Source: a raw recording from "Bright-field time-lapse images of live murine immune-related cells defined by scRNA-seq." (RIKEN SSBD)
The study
The depositors filmed single live mouse cells, then isolated each with an automated cell picker and profiled it by single-cell RNA sequencing, which gave its type. One set covers three cell lines (T cell, leukemia, hematopoietic progenitor); the other covers primary blood CD4+ T, CD8+ T and B cells.

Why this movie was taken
It is one of many recordings pairing a cell's appearance with its sequenced type, and was not chosen for any event. This cell was typed as the leukemia line; the three lines were imaged as a mixture (inferred from the file name). Greyscale bright field, Nikon Ti2-E, 20x objective, one focal plane, no reporter; brightness depends on optical contrast and focus. 30 frames, 1 min apart, 0 to 29 min. The field is a 32 x 32 µm crop, enlarged 4x to 0.08 µm per pixel, with fixed contrast and no frames dropped or averaged. The crop appears re-centred on the cell in each frame (inferred), so travel cannot be read from position. Any other cell in view is of unknown type. No treatment is recorded; medium, temperature and substrate are unknown.

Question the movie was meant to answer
What do the shape, outline and visible texture of a live cell of this type look like over half an hour, and do they change?

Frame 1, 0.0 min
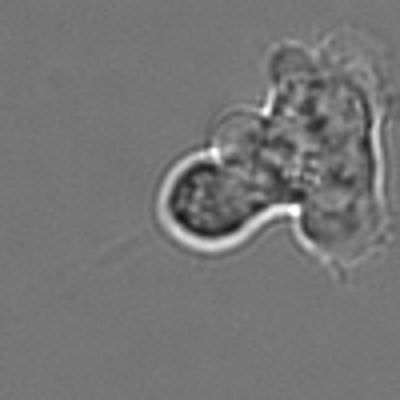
The subject is a live mouse leukemia-line cell, unlabelled, so contrast comes from how its membrane, nucleus and granules bend light. In motile blood cells generally, actin polymerisation pushes out thin lamellae at the front, while myosin II contracts the cortex and gathers the rear into a rounded uropod. Cortex that weakens or detaches under pressure can swell into a bleb. The recording asks how far such a cell's outline and texture change in half an hour, before its type is read from RNA.

The cell already looks strongly polarised and adherent. A broad, flattened, granular region about 15 µm long carries thin, ruffled veils at its margin, as a spread lamella would, and narrows into a compact lobe about 7 µm wide whose thick bright rim suggests taller, rounded cytoplasm. Faint straight lines extend behind this lobe, probably retraction fibres left on the substrate, which would make it the rear. Between the two regions bulges a smooth, nearly granule-free dome, probably a bleb or fluid-rich lamellar lobe.

The granular texture runs through the neck without a clear dividing membrane, favouring one cell, but a round cell pressed against a spread neighbour remains possible. The nucleus cannot be placed confidently, and one frame cannot show movement.

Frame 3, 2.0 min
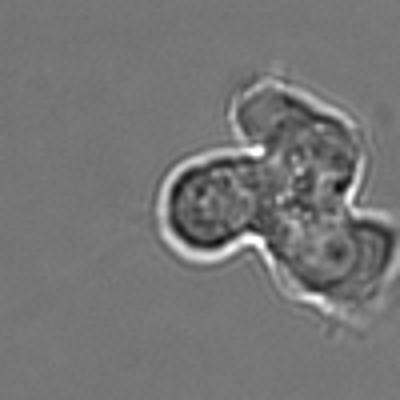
The cell is rebuilding its spread front within a minute or two while its rounded lobe keeps its shape, so the fast remodelling is confined to one side. The smooth dome at the neck has gone by 1 min, leaving a taut concave edge, as a retracting bleb or a short-lived lamella would. Meanwhile the front fans out as a thin, finely spiked veil on one flank and a fringed lobe on the other. By 2 min the first has drawn in to a compact, granule-free lobe, the second reaches past the crop edge with curved folds inside, and a cleft has deepened between them. Probably Arp2/3-driven actin growth is splitting into two competing fronts, with myosin tension pulling in the margin between.

The faint lines behind the lobe are fading, consistent with fibres releasing. A curved border now closes the lobe's inner side: perhaps a nucleus, or a separate round cell, which remains possible because the crop is centred on the lobe.

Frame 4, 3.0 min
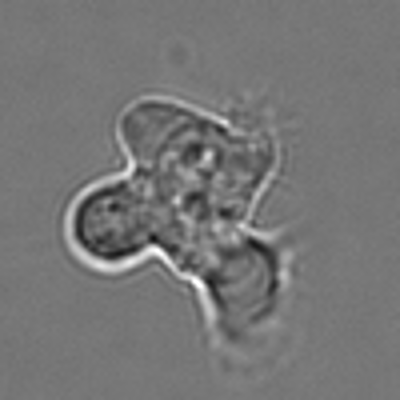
The cell seems to be moving forward and gathering in its rear, while the smooth front beside it re-expands instead of losing out to the other front. The lobe narrows from about 8 to 6–7 µm, and the cleft between it and the smooth front becomes shallower. The curved border on its inner side has gone and granular cytoplasm runs straight through the neck, so I now favour one cell over two. The crop was re-placed here, but if a faint background spot present at both times is fixed to the substrate, the whole cell also advanced about 10 µm toward its spread side; this rests mainly on one mark, so it is provisional.

Granules stop at an arc behind the smooth front, as expected of a dense actin lamella or of a bleb that excludes organelles; contrast alone cannot say which. Rear myosin contraction could be pushing cytoplasm into it. The opposite flank is now uneven with fine spikes, perhaps filopodia or retraction fibres. The other front keeps its folds and blurred fringe, suggesting ruffles lifted out of focus, while round bodies in the centre may be vacuoles.

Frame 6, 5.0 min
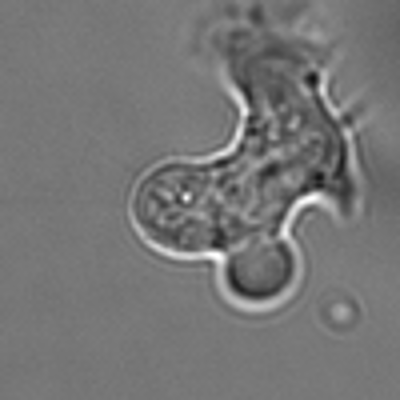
The cell advances into one front, then turns toward another that grows from the formerly spiked flank. By 4 min the smooth front has gone and granular cytoplasm probably fills the ground of the folded one, leaving a blunt finger about 6 µm wide beyond its former tip. By 5 min the spiked flank has spread into a broad lamella with blurred ruffles, a few side spikes and a trailing corner, probably new Arp2/3-driven actin growth. Measured against the fixed background texture, the lobe follows by about 13 µm in these two minutes, so the cell is migrating with its rounded lobe behind.

The finger meanwhile rounds into a knob with a narrowed neck and granules stopping at its base. That favours a pressurised bleb or detached, retracting lamella, rounded by membrane tension, over active spreading.

The rounded lobe is not absorbed; it joins the body through a wider neck by 4 min and is about 8 µm across by 5 min. Its rim thins and winding internal bodies, perhaps mitochondria, become visible, so the lobe has probably flattened, though a focus shift could contribute. The continuous cytoplasm again supports one cell.

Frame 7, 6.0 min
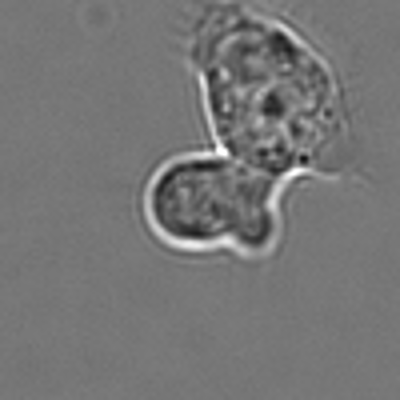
The cell is now pulling its unsuccessful protrusion back and gathering its rear, while the spread front fills and leads. In one minute the knob shrinks from about 6 to 3 µm and fine texture enters it, as when actin refills a bleb and myosin II retracts it; a collapsing lamella could look similar. Lobe and knob have also moved forward with the cell by about 6 µm or more relative to the background.

The spread region rounds out to about 12 µm across and packs in coarse granules. It now sits on the ground the ruffled lamella covered a minute earlier, so advancing cytoplasm has probably filled that front. Its ruffles are reduced to a fringe with a few spikes on one side, and the formerly spiked flank has become a smooth arc with a thin veil.

The neck narrows to about 5 µm and the lobe's thick rim returns, so its flattening at 5 min was brief; the spread edge stays thin, so a focus shift alone is unlikely. A faint line across the neck, with finer texture on the lobe side, probably marks a contractile constriction, but it weakens my case for one cell.

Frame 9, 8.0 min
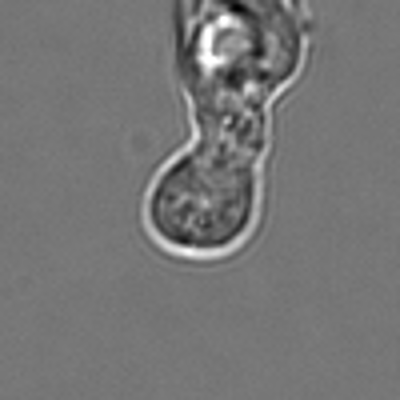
The cell finishes withdrawing its side protrusions and draws itself out along a single axis as it moves along it. By 7 min the knob has merged into a smooth lobe contour, and one flank of the spread end has narrowed to a granule-poor point. Fine fibres at its tip suggest a retracting lamella still held by adhesions. By 8 min the point has gone too, probably through adhesion release and myosin-driven retraction. Only this side of the front was temporary: relative to the background, the lobe has followed the spread end by about 10 µm, most of it in the second minute.

The neck widens from about 5 to 6–7 µm, then settles near 6 µm as a longer column filled with granules, and the lobe rounds to about 8 µm. The line across the neck has vanished and coarse granules run into the lobe, again favouring one cell with a contractile constriction that relaxed.

The far body loses its flat, fringed look and shows a strong bright crescent around curved folds. It has probably thickened or folded upward, perhaps as a ruffle or macropinocytic cup, although defocus or an overlapping neighbour could look similar.

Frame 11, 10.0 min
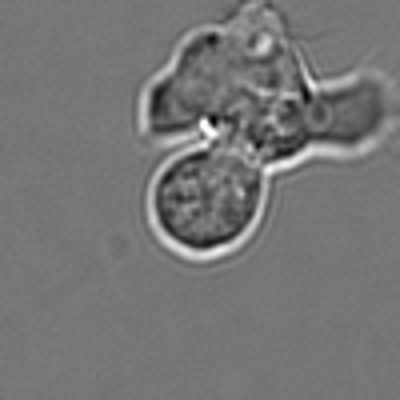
The cell spreads its front sideways into two arms, then gives one up and extends the other, while the rounded lobe stays about 8 µm across with its thick rim. By 9 min the column has shortened into a neck about 4 µm wide. The bright crescent has given way to a thin, ragged sheet on one flank and a smooth, thicker arm on the other. The crescent was therefore a brief fold or change in height, and a separate overlapping neighbour is less likely.

By 10 min the sheet has drawn in by about 7 µm, back to the former margin of the thick body, which now shows as a smooth, thick-edged block separated from the lobe by a tight cleft. The other arm has grown into a blunt finger about 4–5 µm wide, nearly granule-free with a blurred tip, probably an actin-rich pseudopod or bleb lifting off the substrate. Granules crowd its base, as if excluded. The lobe moves about 5 µm in each minute, swinging toward the finger in the second. A narrower, fibre-bearing point on the far side is probably retracting. Uneven actin growth, with a persistently contractile lobe, could explain this; granular continuity through the neck still favours one cell.

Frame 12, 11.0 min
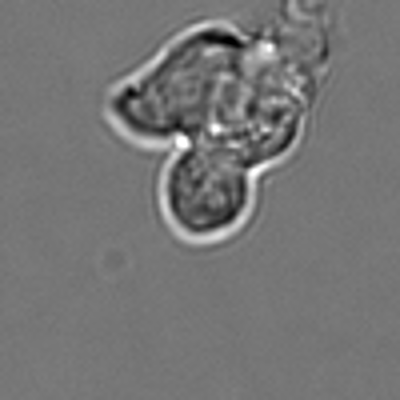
The cell is now pulling its rear forward and emptying it into the body. The rounded lobe, about 8 µm across a minute ago, is down to about 6 µm, while its neck has opened to nearly the same width and granules run through it. Its thick rim persists, so flattening alone is unlikely; myosin II contraction is probably driving cytoplasm forward. If a faint background spot is fixed to the substrate, the rear edge advanced about 2.5 µm. A separate round cell should not shrink like this, which strengthens the one-cell reading.

The blunt finger has withdrawn about 6 µm into a smooth, granule-filled shoulder, so it was another temporary protrusion. The opposing block has pushed out roughly 2.5 µm into a thick, blunt point, perhaps receiving some of the displaced cytoplasm. On the far side, a low-contrast, folded veil reaches past the crop, probably a thin lamella, although whether it is newly extended or the repositioned finger cannot be told at this interval.

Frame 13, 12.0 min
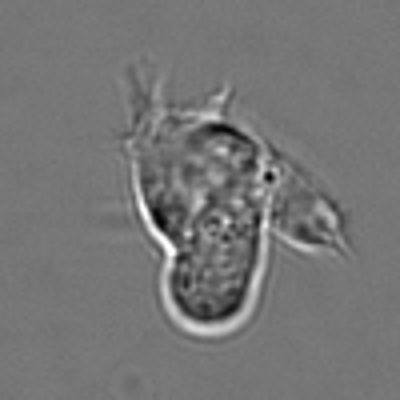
The cell has let go of its side point, kept drawing its rear forward, and spread a new front opposite the rounded lobe. The blunt point I thought was taking in displaced cytoplasm was temporary: a smooth, taut flank replaces it, with faint lines just outside, probably retraction fibres. They lie about where the point's tip should be if the background spot is fixed, which supports using that spot as a reference. By that measure, the lobe's trailing edge moved forward roughly another 2.5–3 µm.

The neck has opened into a granule-filled column about 7 µm wide, notched on one side only, consistent with relaxed constriction and strengthening the one-cell reading. Beyond the thick body, a thin sheet with spikes has spread several micrometres, probably through new actin growth, although the spikes could be retraction fibres. The far veil has withdrawn: the ground it covered is now empty. A flat, granule-poor wing with fibres at its tip lies instead where the smooth shoulder was, pointing toward the ground the blunt finger covered at 10 min. It is probably a retracting remnant of that side, although the shoulder may also have spread.

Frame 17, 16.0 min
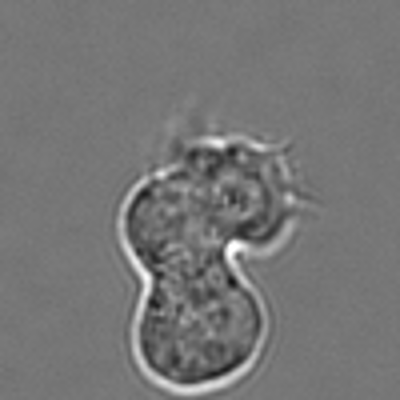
The cell keeps advancing while its rear lobe fills, and the sheet at its leading end collapses. By 13 min that sheet has shrunk to a narrow ridge with a tuft of fibres, so its spikes were more likely retraction fibres than a stable new front. The flat wing rounds up in place into a smooth dome almost free of granules beside the neck, probably a bleb or fluid-rich lamella.

At 14 min the dome is a lower shoulder merging with the lobe, and granules follow; by 15 min the lobe has widened from about 7 to 10 µm, with a thinner rim. Relative to the background, the dome holds its place along the cell's path from 13 to 14 min while the lobe creeps up to it, and by 15 min the dome's outer ground is empty. The rear therefore probably took up the dome's contents as it retracted, with tension at the tapered, folded end perhaps adding flow. From 12 to 16 min the lobe moves about 10 µm forward and sideways and the body's front margin also advances, so polarity did not reverse and the lobe is still the rear.

By 16 min the far end has widened again into a curled side lobe with folds and fine spikes, above a deep cleft, probably renewed ruffling. Granules still fill the 6–7 µm neck, supporting one cell.

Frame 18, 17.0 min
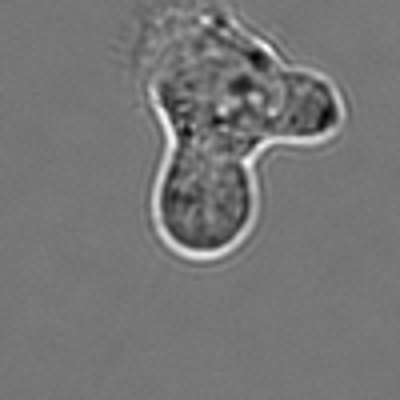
The cell empties its swollen rear as it surges forward, while a thin front spreads again at the opposite end. The lobe narrows from about 10 to 8 µm and regains its even, thick rim, so its swelling was brief, and it advances about 8 µm after less than 2 µm in the previous minute. Release of rear adhesions with cortical myosin contraction could push contents forward in this way, though shape and travel cannot separate this from pull by the front.

The smooth shoulder beside the neck has drawn in to a taut, slightly concave flank, and beyond it the far body fans out into a low-contrast, folded sheet fringed with fine spikes, probably an actin-driven lamella. The faint wisps there a minute earlier may have been its lifted precursor.

The curled side lobe has left its former ground, and a smooth, granule-containing arm about 6 µm wide now stands roughly 5 µm further forward. Either the ruffle was carried along and filled with cytoplasm, or it withdrew and the arm is new. Round bodies at its base may be vacuoles, possibly macropinosomes. Granular continuity through the roughly 6 µm neck still fits one cell.

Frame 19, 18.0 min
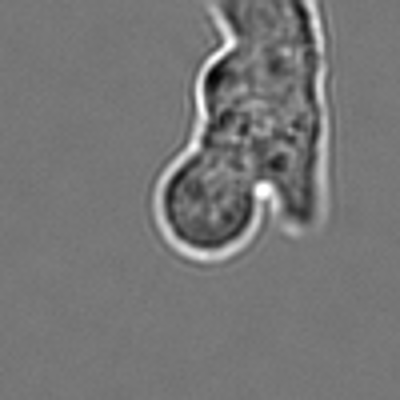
The cell is stretching along the axis of its rounded lobe and folding its side arm back against that axis. The smooth arm that stood out sideways is gone. In its place, a granule-poor point with a soft, blurred tip reaches about 3 µm back beside the lobe, across a tight cleft. The tip lies on ground that was bare a minute earlier, behind the arm's former edge, so it was not simply left in place as the body moved on. The arm probably swung back and narrowed as its contents drained, although retraction with a new flap would look similar at this interval.

The flank from the point past the crop edge is nearly straight, suggesting membrane and cortex under tension. The fringed sheet on the other flank has withdrawn, since its ground is now empty, and the body there is a thick granular column about 9–10 µm wide with a smooth bulge. The column continues past the crop into new ground, so the front itself cannot be judged.

The lobe moves forward about 4 µm and stays about 8 µm across with an even rim, while granules still run through its roughly 6 µm neck, again fitting one cell.

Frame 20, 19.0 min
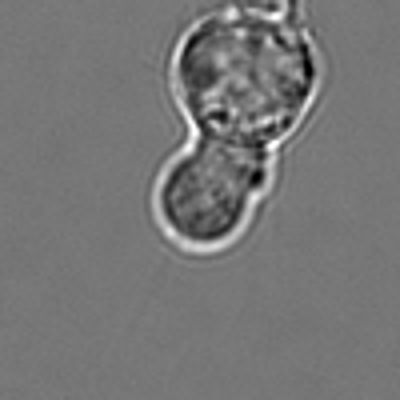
The cell surges forward with its rear, and the body just ahead of it rounds up, probably because adhesion release and myosin II contraction briefly outweigh actin-driven spreading. In one minute the rounded lobe, still about 8 µm wide, slides about 10 µm into ground that the base of the granular column had covered. The body ahead is a nearly round, thick-rimmed mass about 11–12 µm across, joined by a neck near 6 µm. Most of it lies beyond the field seen a minute earlier, so its change from the column's shape was not followed directly. The backward point has gone from its old ground, now about 12 µm behind, so it was released; a low ledge holding one dense body against the lobe's flank may be what remains.

At the opposite end, a narrow process runs past the crop, perhaps a tether left as a former front pulled in, or a new protrusion.

A dark arc now crosses the neck, with coarse granules crowded on the body side and finer texture in the lobe, much as at 6 min. A cortical constriction that holds organelles back could produce this, but so could two pressed cells, so my one-cell reading weakens again. That earlier line vanished as granules ran through, so I still favour one cell.

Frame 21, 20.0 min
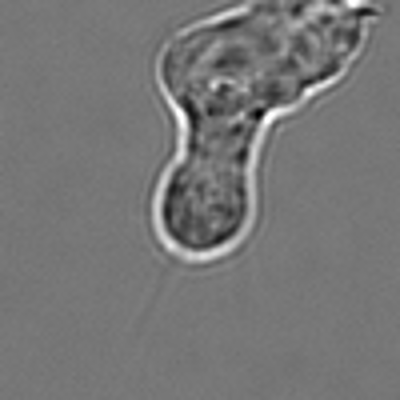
The cell reverses its rounding within a minute, spreading its body again and drawing the neck out behind it. The nearly round body, about 11–12 µm across, is now a flatter wedge at least 16 µm wide, extended mainly toward one flank. Its outline is thinner in places and faint folds show inside, as expected if actin-driven spreading has regained the upper hand over cortical contraction. A bright, dark-edged fold at the crop margin may be a lifted ruffle, but the leading edge is cut off.

The neck stays about 6 µm wide but becomes a column roughly 4 µm long, and the ledge beside the lobe has smoothed into its taut flank. The front is probably pulling against a rear still holding the substrate: the lobe, still about 8 µm across, moves only about 3 µm, and a faint straight line about 8 µm long, probably a retraction fibre, trails from it.

The dark arc has vanished and granules enter the neck, so a temporary constriction in one cell again fits better than two pressed cells.

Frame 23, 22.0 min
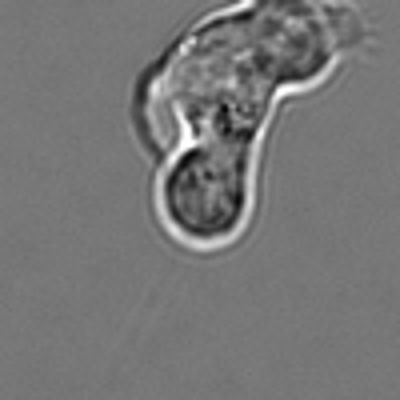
The cell throws a new front out on the flank opposite the 20 min wedge, then drives its rear forward past it. By 21 min the wedge's side has become a nearly straight, taut edge, while the other flank puts out a granule-poor flap about 5 µm wide with a spiked corner, so the wedge was another temporary front. By 22 min the flap lies along the neck down to the lobe's shoulder. Most of its 21 min ground is bare, and it has not moved rearward over the substrate: it drew in toward the body while the lobe advanced about 8 µm and came up beside it. The neck's bright edge remains visible inside the flap, and the flap's own border has reversed contrast, dark outside and bright within. It is therefore probably an actin-rich ruffle lying above the substrate, although a bleb beside the neck could look similar.

On the former wedge side, a rounded bulge now ends in a thin, spiked veil, either new spreading or retraction. Coarse granules crowd the neck while the lobe stays 7–8 µm across, with a partial dark arc at its shoulder, probably renewed constriction. Longer faint lines trail behind the lobe, as expected of fibres left by an advancing rear.

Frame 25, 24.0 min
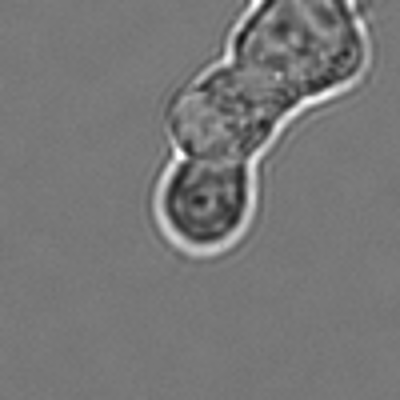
The cell pulls in its side protrusions and lines up again as a bent chain of rounded regions while its rear runs forward about 14 µm in two minutes, as if cortical contraction and adhesion release have taken the lead. By 23 min the curled flap merges into the body flank, and by 24 min the flank shows a granule-poor, thin-edged bulge beside the neck. The flap was therefore continuous with the body, whether ruffle or bleb. On the opposite flank the spiked veil is reduced to a faint point and then replaced by a smooth shoulder, which favours retraction over new spreading.

Granular cytoplasm meets the lobe at 23 min behind a convex border, which flattens into a faint line across the roughly 5–6 µm junction at 24 min. A contractile ring holding back organelles, a nucleus at the neck, or the body pressing over the advancing rear could produce this border. It has now lasted two frames, so two pressed cells become more plausible again. The lobe stays 7–8 µm wide, so little of the body's contents seems to have entered it.

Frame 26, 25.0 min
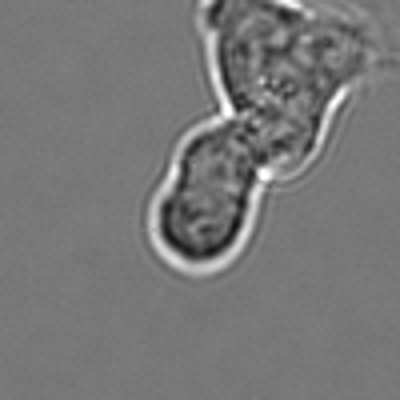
The cell surges about 11 µm forward at its rear, joining the rounded lobe to a smooth column while the spread body fans out again to one flank. The lobe now lies on ground that the middle of the chain covered a minute earlier. Its sharp junction has opened into a shallow waist about 7 µm wide, and the line across it is gone, so lobe and neck form one thick-rimmed column about 13 µm long. The thin-edged bulge beside the neck is no longer separate; it was probably drawn into this column as its cortex tightened and the segment rounded up.

The narrowest point is now an oblique notch, about 6 µm across, between column and body. It may be the second narrowing of the 24 min chain or a new one. Coarse granules crowd it while the column's texture stays finer, as if contractile cortex were again holding organelles back. A boundary that opens within a minute fits a transient actomyosin ring better than two pressed cells.

Beyond it, the smooth shoulder has given way to a blurred edge with faint lines running outward, either a new ruffled lamella or retraction fibres.

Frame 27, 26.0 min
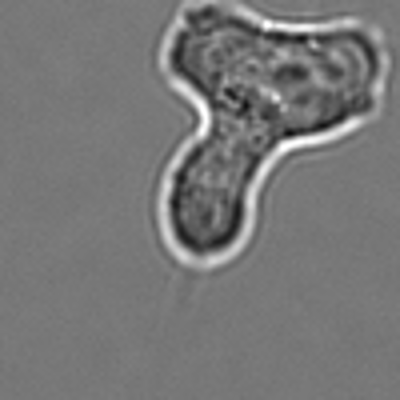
The cell opens the notch I described at 25 min and spreads its front sideways into a T shape about 17 µm wide, with arms on both flanks and a taut, concave edge between them. Each arm carries a small folded patch at its corner, and the larger one also has a curved fold inside its tip. Actin growth is probably strongest in the two arms, while cortical tension holds back the margin between them, much like the split front at 2 min.

The shoulder overhanging the notch has been drawn into the larger arm. That arm's blurred edge and outward lines have given way to a thick bright rim, so cytoplasm has probably filled a thin lamella there.

The column's waist has smoothed out, leaving an even lobe about 7 µm wide. Granules grade through the roughly 6 µm neck with no line across it, again favouring one cell with a relaxed constriction. The rear has stopped, moving less than 1 µm after its run of the previous minute. Faint lines about 4–5 µm long trail from the lobe, probably retraction fibres from that run that still tether it while the front spreads.

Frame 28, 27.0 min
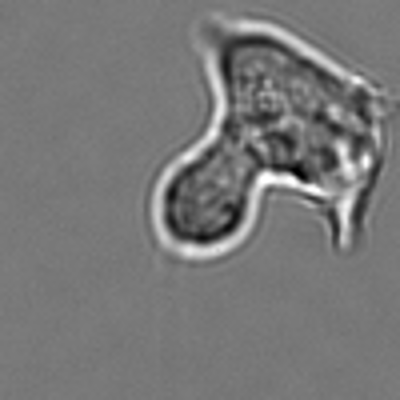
The cell releases its rear and shifts its activity into one arm of the T, letting the other shrink to a point with a soft, blurred tip, so the even split at 26 min was brief. The concave margin between the arms has become a long, nearly straight edge, as expected of cortex under tension. The favoured arm is now coarsely folded and has put out a granule-free finger about 5 µm long, angled back toward the rear. The finger is bright inside with dark borders, like the 22 min flap, so it is probably a ruffle or pseudopod lifted off the substrate, though a fold left by a collapsing lamella could look similar.

The rear column shortens from about 12 to 8 µm and rounds into a lobe still near 8 µm wide as it moves about 7 µm forward, probably through myosin contraction pushing cytoplasm ahead. Its trailing lines have almost gone, consistent with fibres releasing. The neck narrows slightly, to about 5 µm, with only a short dark streak on one side and no complete border, which still fits one cell.

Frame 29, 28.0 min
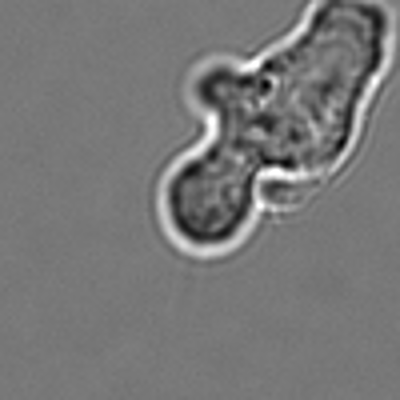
The cell gives up the folded arm and drives a new front out between its two former arms, where the margin had been straight and taut. In one minute a blunt column, about 6 µm wide at its tip, has grown well past that margin and beyond the crop edge. Curved folds and few granules near its tip suggest an actin-rich front with granular cytoplasm following behind. The flank that held the folded arm is now smooth, so that arm was another temporary front.

The finger has gone and its former ground is bare; a thin, pale flap about 4–5 µm long lies in the angle between body and lobe, where the base of the body was a minute earlier. It is probably thin membrane left as the body's edge drew in, although a new ruffle would look similar. The opposite point rounds into a blurred knob without moving over the substrate: the lobe came about 4 µm closer by advancing. Its rounding suggests a protrusion losing its spread shape, or a bleb.

The lobe stays about 8 µm across and texture runs unbroken through its roughly 5 µm neck, again fitting one cell.

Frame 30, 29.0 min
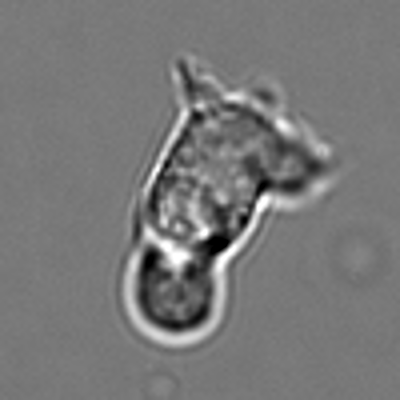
The cell moves its body up into the ground of the 28 min front and pulls its rear in behind it, ending the recording polarised but still changing. The lobe advances about 8 µm, and the body now covers the place of the blunt column, with an oblique margin about 14 µm across lying further ahead, so that front was filled rather than withdrawn. The margin carries a thin, spiked veil at one corner and a thick, blurred arm at the other. The veil could be new actin-driven spreading or a retracting lamella. The knob's ground is bare, leaving a straight, taut flank, and the flap has left the angle beside the lobe.

A bright, bent border now crosses most of the junction, with a dense patch beside it and coarse granules packed on the body side. A deep actomyosin constriction or the body folding over the incoming lobe could produce this, but it is the strongest border so far, so two pressed cells cannot be excluded. The lobe's earlier filling and emptying still favours one cell. Over half an hour, individual protrusions mostly lasted a minute or two, while the lobe kept returning to 7–8 µm and stayed at the rear of a cell that kept migrating.

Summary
The cell is a persistently polarised, fast-migrating amoeboid cell: a spread, granular body makes and abandons fronts while a rounded lobe follows as its rear. The fixed background texture allows travel to be followed despite the moving crop. From 6 to 29 min the lobe moved about 108 µm net, about 4.7 µm per minute on a fairly direct path, and in every resolved minute it moved toward the body. The rear moved in stops and runs: less than 1 µm in the minute to 26 min, but about 10–11 µm in those ending at 19 and 25 min. Actin growth probably drives the veils and ruffles, and myosin contraction probably drives rear release and tightens the neck; neither was labelled. At 0–2 min the rear hardly moved while fronts spread. The cell turned toward a new lamella by 5 min, drew out along one axis by 8 min, and sent out opposing arms at 9 min. The lobe shrank to about 6 µm at 11 min, swelled to about 10 µm by 15 min without any reversal of direction, and was back near 8 µm at 17 min as it surged forward. The front formed a T at 26 min and a blunt column at 28 min, which the body had filled by 29 min.

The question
The movie answers this partly. The outline changes strongly: most protrusions last one or two minutes, as comparing 0, 8, 17, 24 and 29 min shows, while a thick-rimmed lobe, usually 7–8 µm wide, recurs throughout. The visible texture stays coarse and granular in the body, usually finer in the lobe and sparse in new protrusions, although its distribution shifts and focus affects it. The front often leaves the crop (8, 24 min), so whole-cell area and front dynamics cannot be measured, and the step from 2 to 3 min is uncertain. One cell cannot represent the leukemia line, and a pressed pair is not fully excluded. Another recorded cell of this line also carries a rear knob with trailing lines, though a smaller one.

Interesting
First, a border repeatedly crosses the neck (6, 19, 23–24, 29 min) and had vanished after each earlier appearance. It could be a transient actomyosin constriction that sorts organelles, or the body pressing over a rear that is running into it. I am moderately confident it lies within one cell. Membrane dye, a nuclear stain and myosin imaging would test this, and would show whether the RNA sample could be a doublet.

Second, the lobe fills and empties yet returns to 7–8 µm. Cortical tension could set that size, or the nucleus could sit there: the 24 min rings around a dark spot are suggestive but could be diffraction. Confidence is low. Nuclear labelling, volume imaging and myosin inhibition would distinguish these. In human chronic lymphocytic leukaemia cells, a uropod also marks the rear of polarised cells, which move faster than round ones (PMC7010256).

Third, single fronts rarely persist, yet the direction of travel does. A stable rear, rather than any one front, may therefore hold polarity, with stops and runs set by adhesion and release of the rear. I am confident of the turnover and the travel, not of the cause. Wider-field actin imaging, Arp2/3 or myosin inhibition and varied substrates would test it, and separate blebs from lamellae.

